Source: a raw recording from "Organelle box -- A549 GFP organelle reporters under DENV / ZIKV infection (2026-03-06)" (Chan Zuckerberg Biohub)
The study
Live A549 human lung adenocarcinoma cells, each well carrying one GFP-tagged organelle marker, were imaged in 3D every 6 hours on a spinning-disk confocal, in Dengue-infected, Zika-infected and two uninfected control wells. The collection appears meant to allow organelles to be compared between conditions over time; the record states no specific hypothesis.

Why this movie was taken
It is one of 9 fields from Zika well D2 for this marker, not chosen for what it shows; it may be uneventful. Left panel: GFP-tagged TOMM70, a mitochondrial outer membrane marker, as a maximum projection that may not span the cells' whole depth (gamma 0.7; brightest parts can saturate). Right panel: label-free phase of the same field, one plane. Scale 0.353 µm per pixel. Only 4 frames, at 0, 6, 12 and 18 h after the first; filming began a few hours after virus was added, dose not given. No channel reports which cells are infected. Cells can move, divide or detach unseen between frames. Bleaching, drift and focus are uncorrected. Fields of one well may overlap and are not independent replicates.

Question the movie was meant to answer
In a Zika-exposed well, do the mitochondrial marker's distribution and the cells' shape, number or position change over 18 h, and if so how?

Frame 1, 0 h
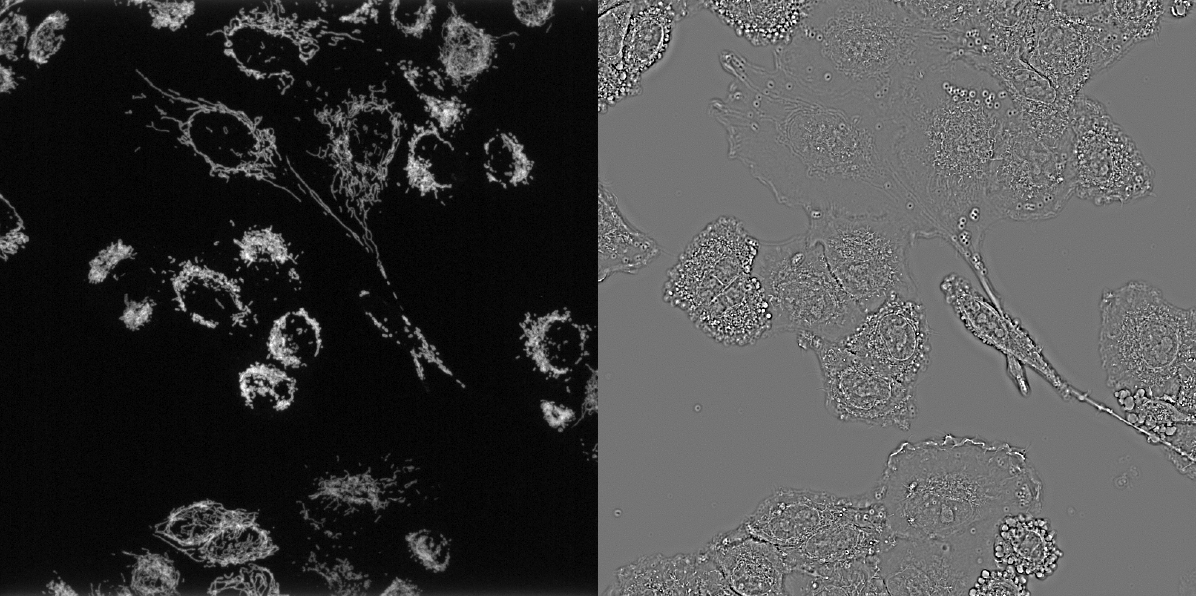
These A549 lung epithelial cells carry GFP on TOMM70, an outer-membrane receptor that receives chaperone-bound precursor proteins for mitochondrial import. In other work it also links the antiviral adaptor MAVS to downstream signalling. The marker therefore outlines mitochondria, whose shape reflects fusion, fission and transport along microtubules, but does not report their membrane potential or respiration. Zika virus replicates on ER membranes, and other studies describe both elongated and fragmented mitochondria during infection, so the experiment can probe whether the network or the cells themselves change.

A few hours after virus addition, the population is already mixed. Large, thin, spread cells hold long mitochondrial tubules that surround the dark nucleus and run in parallel into a tapering process, probably along microtubules. More compact neighbours pack short, dense mitochondria into perinuclear rings or one-sided caps; crowding in thicker cells may make these look more fragmented than they are. In phase, some cells are full of refractile granules or vesicles, and a rounded, bubbly cell near the lower spread cells has its mitochondria drawn into a small mass, perhaps from stress or early death. Most cells remain attached, in islands separated by bare substrate. None of this identifies infected cells, since uninfected A549 cells also vary; this is the starting point for comparison.

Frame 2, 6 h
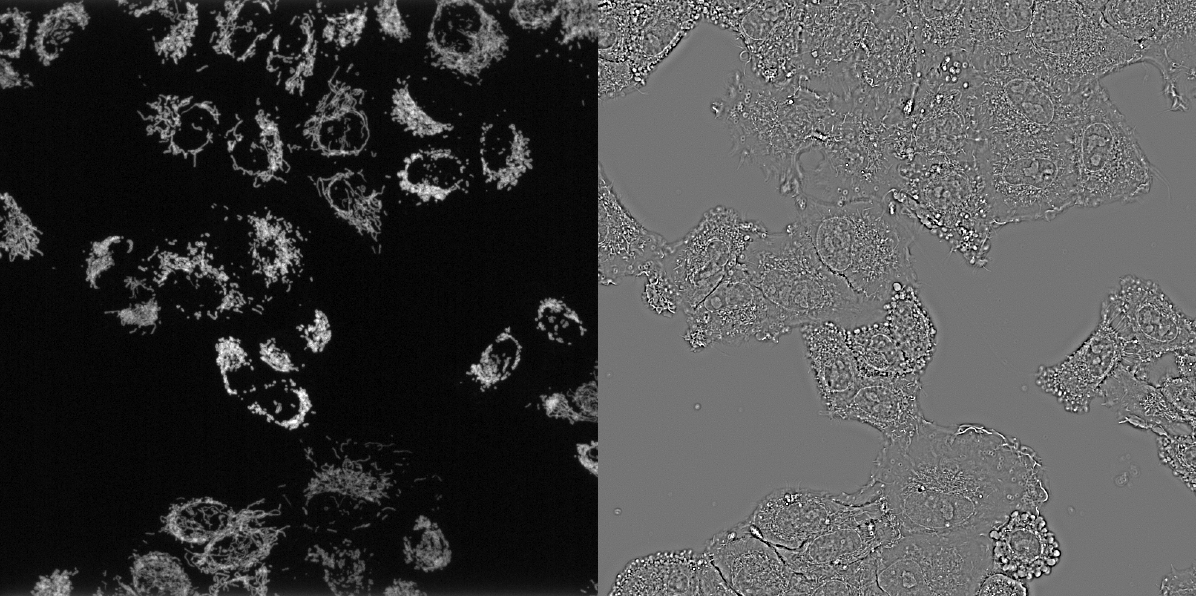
The population is still attached and probably still proliferating. The upper island is more crowded, with smaller cells where broad, thin cells lay, and extra mitochondrial rings and caps appear there and in the small central cluster. Division is a likely source, but no mitosis was caught and migration could contribute. The long process and the spindle-shaped cell beside it have left the open gap, by retraction or movement, so the aligned mitochondrial tracks there are gone. At the island's lower edge, two neighbours still have fine tubular networks, whereas more compact cells hold short, crowded mitochondria.

There is thus no uniform fragmentation or perinuclear collapse. Loss of the longest tubules accompanies the change in cell shape, which could explain it without a viral effect. The granular cells at the left of the central island have flattened. The bubbly cell remains attached with a somewhat broader mitochondrial mass, weakening my earlier suggestion of early death. The large ruffled cell keeps its mitochondrial fan.

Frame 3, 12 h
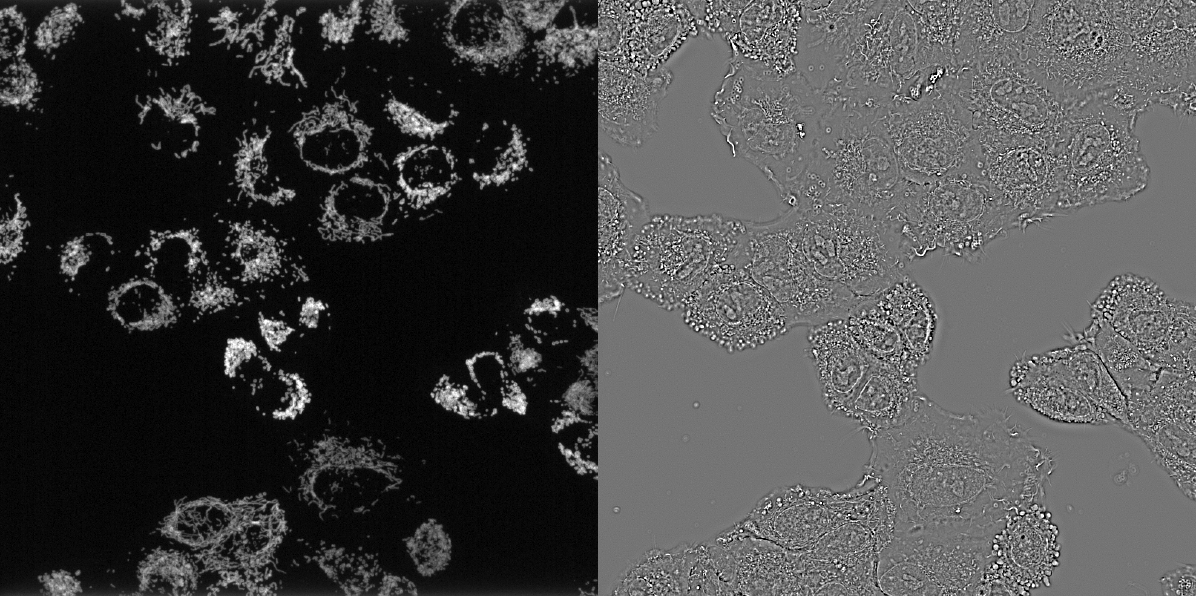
The mitochondrial network breaks into more short, separate pieces in several parts of the field while the cells spread. For a given mitochondrial area, small isolated mitochondria are about 25 to 40% more numerous than at 6 h, chiefly in the upper and central islands, where short rods and dots now surround some nuclei. Fission outpacing fusion is the likely cause, though no single event is resolved and thinner, better-separated cells could contribute. The small central cluster barely shares the change, and its compact cells simply hold their mitochondria in tighter one-sided caps. Two uninfected fields of this experiment show little or no such rise over these hours, so a Zika effect is possible but unproven.

The two neighbours at the upper island's lower edge still carry tubules, but the tapered one has broadened and its mitochondria ring the nucleus, as expected if microtubule tracks reorganise with cell shape. At the left of the central island, a cell that showed only a small mitochondrial patch now has a full perinuclear ring, probably because it spread. In the right-hand group, the leading cell region has enlarged, with two mitochondrial masses joined by an arch; division or rearrangement could explain this. The large lower cell has lost much of its ruffling, and its fan curves around the nucleus. The bubbly cell has spread and stayed attached, further evidence against early death.

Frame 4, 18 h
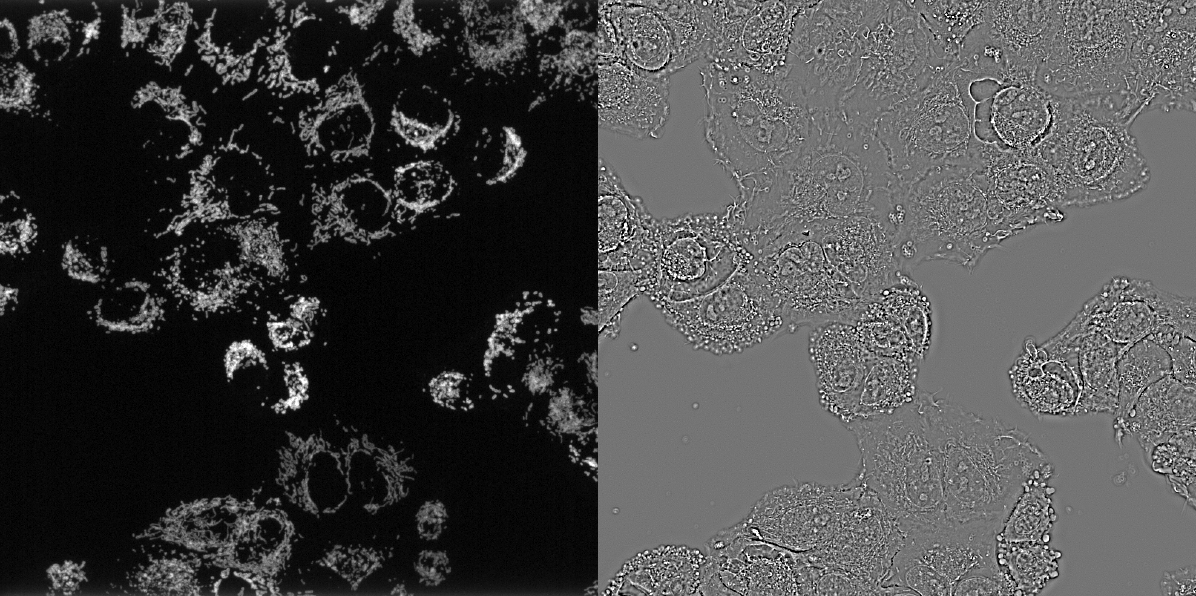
At least three cells have pulled their contents into a compact, sharply outlined body beside large clear compartments not present at 12 h. The upper-island cell is a rounded body about 20 µm wide, with its mitochondria in a perinuclear cup and clear lobes about 10 µm across on one side. The compact cell leading the right-hand group carries similar lobes, and at the left of the central island a rounded, mitochondria-containing body sits against a clear crescent. Blebbing, swollen vacuoles, retraction from neighbours or one cell lying within another could explain these. Mitosis is less likely for the upper-island cell, whose nucleus still seems to show nucleoli.

Other cells are probably still dividing and partitioning their mitochondria. The large lower cell, which had one nucleus inside a curved fan, has given way to two side-by-side nuclei, each with its own network and with a boundary between them in phase. Beside it, the bubbly cell's single mass has become two, in two adjoining bodies. Division is the likeliest explanation for both pairs, although no mitosis was caught; if so, my early-death suggestion for the bubbly cell was wrong.

The upper island's two lower-edge neighbours carry shorter rods among fewer long tubules. Across the field, small separate mitochondria stay about as common as at 12 h, so the network has neither recovered nor clearly broken up further. No signal ties either change to infected cells.

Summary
TOMM70 sits on the mitochondrial outer membrane, where it receives proteins for import, so its GFP tag shows how fusion, fission and microtubule transport shape the network. At 0 h, broad, thin cells held long tubules, some aligned in a tapering process, while compact cells held short, dense perinuclear mitochondria. By 6 h the long process had left the gap and the upper island was more crowded with smaller cells, through division, migration or both. By 12 h islands had spread, and small separate mitochondria had become more common, mainly in the upper and central islands; the small central cluster instead tightened its caps. By 18 h the large lower cell had been replaced by two adjoining cells, each with its own network, and the bubbly cell by two bodies, both probably by division. At least three other cells had drawn into sharply outlined bodies beside large clear lobes or a crescent. The lower-left pair stayed largely tubular, and most cells remained attached.

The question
The movie answers partly. Both the mitochondria and the cells change. The longest aligned tubules disappear between 0 and 6 h as cell shape changes. Small isolated mitochondria, counted per mitochondrial area, rise by about 25 to 40% between 6 and 12 h and stay up at 18 h: a partial fragmentation, not a uniform one. Cells spread and probably divide, and cell cover rises from about 59% to 70% of the field. There is no general perinuclear collapse or widespread cell loss; the lack of loss says little about infection, since normal A549 cells kept their confluency for six days after low-dose Zika in other work (PMC7349056). Two other fields of this Zika well also gained small mitochondria by 18 h, whereas three uninfected fields ended near their starting level, one after a transient rise. That fits a Zika effect but does not establish it: fields of one well are not independent, the control cells are more crowded in places, and no channel identifies infected cells.

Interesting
1. Three cells gain clear lobes or a crescent at 18 h while keeping clustered mitochondria. Zika can cause ER-derived vacuolation in other cells (PMC6971992), but blebbing, retraction or cell-in-cell contact would also fit. Clear clefts beside rounded cells appear at 18 h in another field of this well; none were noticed in three uninfected fields then, though controls do contain rounded, sharply outlined cells. Low confidence, judged by eye. Minute-scale imaging with an ER marker, viral antigen and a membrane-integrity dye would separate these.

2. The partial fragmentation may be a viral effect. Other studies found fragmented mitochondria in Zika-infected retinal cells (PMC7381349) and fission driven by viral NS4A in trophoblast cells (PMC10539660). Cell thickness, crowding and well differences could also produce it. Moderate confidence in the change, low in its cause. Replicate wells, viral antigen and a fission inhibitor would test it. One-sided mitochondrial caps, by contrast, also occur in uninfected cells and are no sign of infection alone.

3. The bubbly cell survives, spreads and probably yields two similarly bubbly bodies by 18 h. Similar surfaces occur in uninfected wells, so this state may be tolerated rather than a sign of dying. Division is likely, though fragmentation is not excluded; inheritance is a guess. Frequent imaging with nuclear and caspase reporters would test both.

